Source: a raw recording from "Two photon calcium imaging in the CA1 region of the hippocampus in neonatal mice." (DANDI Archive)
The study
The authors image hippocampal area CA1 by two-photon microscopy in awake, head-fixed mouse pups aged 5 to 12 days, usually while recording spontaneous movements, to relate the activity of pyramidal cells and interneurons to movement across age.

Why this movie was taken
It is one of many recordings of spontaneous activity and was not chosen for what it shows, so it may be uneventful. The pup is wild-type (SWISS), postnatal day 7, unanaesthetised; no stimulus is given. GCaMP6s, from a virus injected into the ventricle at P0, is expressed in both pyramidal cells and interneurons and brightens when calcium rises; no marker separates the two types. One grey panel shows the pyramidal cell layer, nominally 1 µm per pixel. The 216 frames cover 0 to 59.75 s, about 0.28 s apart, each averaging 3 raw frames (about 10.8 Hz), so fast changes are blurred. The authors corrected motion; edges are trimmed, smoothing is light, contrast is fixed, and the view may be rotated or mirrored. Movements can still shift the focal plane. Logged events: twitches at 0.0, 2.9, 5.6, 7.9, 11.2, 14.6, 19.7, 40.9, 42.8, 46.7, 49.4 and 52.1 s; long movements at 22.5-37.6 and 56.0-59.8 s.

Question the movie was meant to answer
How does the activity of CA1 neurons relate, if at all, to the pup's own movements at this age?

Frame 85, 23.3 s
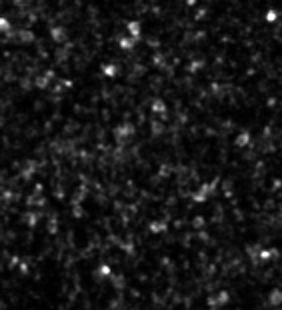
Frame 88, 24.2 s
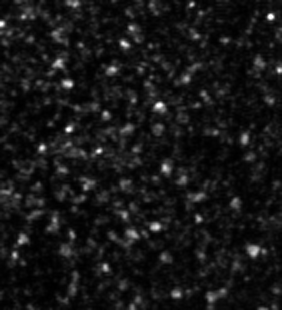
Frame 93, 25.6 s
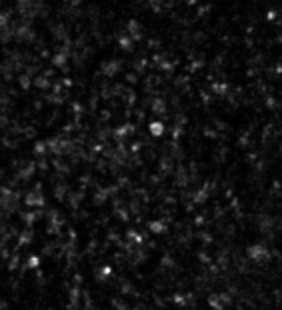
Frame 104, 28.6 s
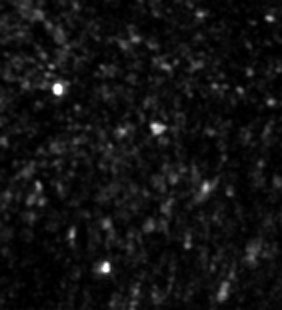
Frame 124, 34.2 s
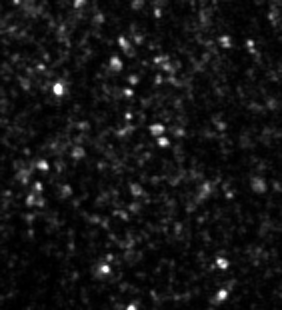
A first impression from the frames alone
The same two neighbours light up in the same order early in both long movements. Seen: the right-hand neighbour is bright at 23.3-24.2 s, about 1 s after the 22.5 s movement onset, and fades by 25.6 s. The left soma then becomes intense at 27.0-27.2 s. In the second long movement (onset 56.0 s) the neighbour is visible at 57.8 s and bright at 59.2 s, and dims slightly by 59.8 s as the left soma brightens. In the sheet frames outside the two long movements the neighbour is not conspicuous at this spot. Inference: this could be a repeated sequence time-locked to sustained movement, with an early cell and a cell lagging by about 4 s. The notes treat the left soma as one long-active cell and do not report the repeated order. Two repeats only; in both, movement could have brought the same plane into focus.

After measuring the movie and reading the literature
Two neighbouring cells, repeated order not established
Two adjacent hippocampal cells in a week-old mouse pup brightened strongly only in its two long movements, but a clear order was seen in just one of the two, and a wave of activity across the field began at the same time.

The needed test, the same two cells over many long movements, cannot be run: the clip holds two, the second cut off. The test that could be run on order failed. A clear order appears in 1 of 2 movements; in the other, 19 onset criteria split 9 for the left cell, 9 for the neighbour, 1 tie.

At one week of age, CA1 is still driven by the pup's own body. The first reader saw two adjacent somata that seemed to fire in the same order, about 4 s apart, in both long movements.

The cells are real. Both brighten strongly in 2 of 2 long movements and are near baseline otherwise, apart from one marginal rise of the neighbour (4.1 SD at 52.0 s) and the left cell's decay to 39.2 s. The neighbour's transients start 0.84 and 1.80 s after onset and match in shape. Spill-over between the two is excluded.

In the first movement the left cell follows by 3.6 s at half-maximum. In the second the starts differ by about one frame, in a direction set by the threshold; three-frame averaging cannot resolve less. The left cell is still climbing at the end. What repeats is only that the neighbour peaks while the left cell has yet to reach its highest value.

Movement bringing one plane into view is not supported: surroundings at the two bursts are not unusually alike, and different cells accompany the pair. Blur may shape the left cell's second ramp.

Is the pair special? The 302 cells start 47 and 31 transients in the 2 s after the two onsets, against 16 expected (p about 0.009), so the neighbour joins a wider burst. But long movements as a whole hold no excess of onsets (33% in 32% of the time), and cells exclusive to them are as many as expected (5 against 3.8). Twitches show no rise here, unlike the paper's average. Order does not carry over (rho 0.13), and in a P9 pup near pairs keep it 8 times and reverse it 7. One hint runs the other way: the bursts share 8 cells against 3.9 expected, uncorrected p = 0.025 of 28 tests.

Cause and cell type are untested. The nearest paper, the source, reports activation after movement before P9; another describes recurring motifs at P3-4 and near-random recruitment at P10-12. Neither, in the passages read, reports pair order. What remains is one pair in one clip.

One lead, seen once and clipped: the left cell's plateau, the longest in the field (10.8 s), ends 0.2 s after the movement does.

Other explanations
(1) Pure coincidence of two sparse cells chosen by eye: about 0.12; the field counts do not exclude it. (2) Movement brings the same plane into focus: about 0.07. For: elongated, blurred somata in frames 208 and 215, and correlation with the mean image falls at times of movement. Against: surroundings at the two bursts are no more alike than other frames (local r = 0.32, 30th and 9th percentile; whole field 41st); different bright cells accompany the pair; 9 steady structures do not brighten with either cell (r = -0.31, -0.16; few and noisy). It could still shape the left cell's slow second ramp. (3) A repeated sequence or coupled pair: about 0.05. For: the neighbour peaks before the left cell's highest recorded value in 2 of 2. Against: tied starts, no repeated lag, no order carry-over. (4) Optical spill-over: excluded by distance controls.

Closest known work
PMC9363116 (opened, passages): nearest. Same: same dataset, CA1 activation after movement at P5-8, movement-associated cells. Differs: averages over movements and cells, no pair order. PMC9762703 (opened, passages): in vivo two-photon CA1; recurring co-activation motifs at P3-4 (5.9 motifs), almost random recruitment at P10-12, more stable after eye opening. Differs: nitrous oxide, patterns per time bin, not aligned to movement in the passages read. PMC10217913 (abstract only): somatosensory stimulation evokes hippocampal early sharp waves in neonatal rats. PMC11489827 (abstract only): neonatal CA1 synchrony. Left as new: only that two adjacent cells were almost exclusively active in both long movements of one clip; no order or rule.

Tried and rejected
Tests the claim needs: repeat over more long movements of the same cells (cannot be run; n = 2); order robust to criterion (run, failed: 9/9/1); order carry-over in the field (run, none); near-pair order in the main movie (no scorable pair, the target ties); P9 movie (rho 0.21, 0.32, -0.03, none significant); focus control (run, no support for a common plane, weak); inert second channel (absent); cell type (no marker). First ROI detection by per-pixel z-score picked off-centre positions and missed the left cell's second event; replaced by fixed contrast. Projection, averaging, excerpting: averaging 3 raw frames leaves order within about 0.28 s unresolved, so it could create or hide the second-movement order; 8-bit clipping flattens the left plateau; the excerpt (648 of 12500 raw frames, about 5%) makes the apparent exclusivity uncertain and cuts the second movement at 3.8 s. None of these would create the large transients themselves. Single plane, no projection stated.

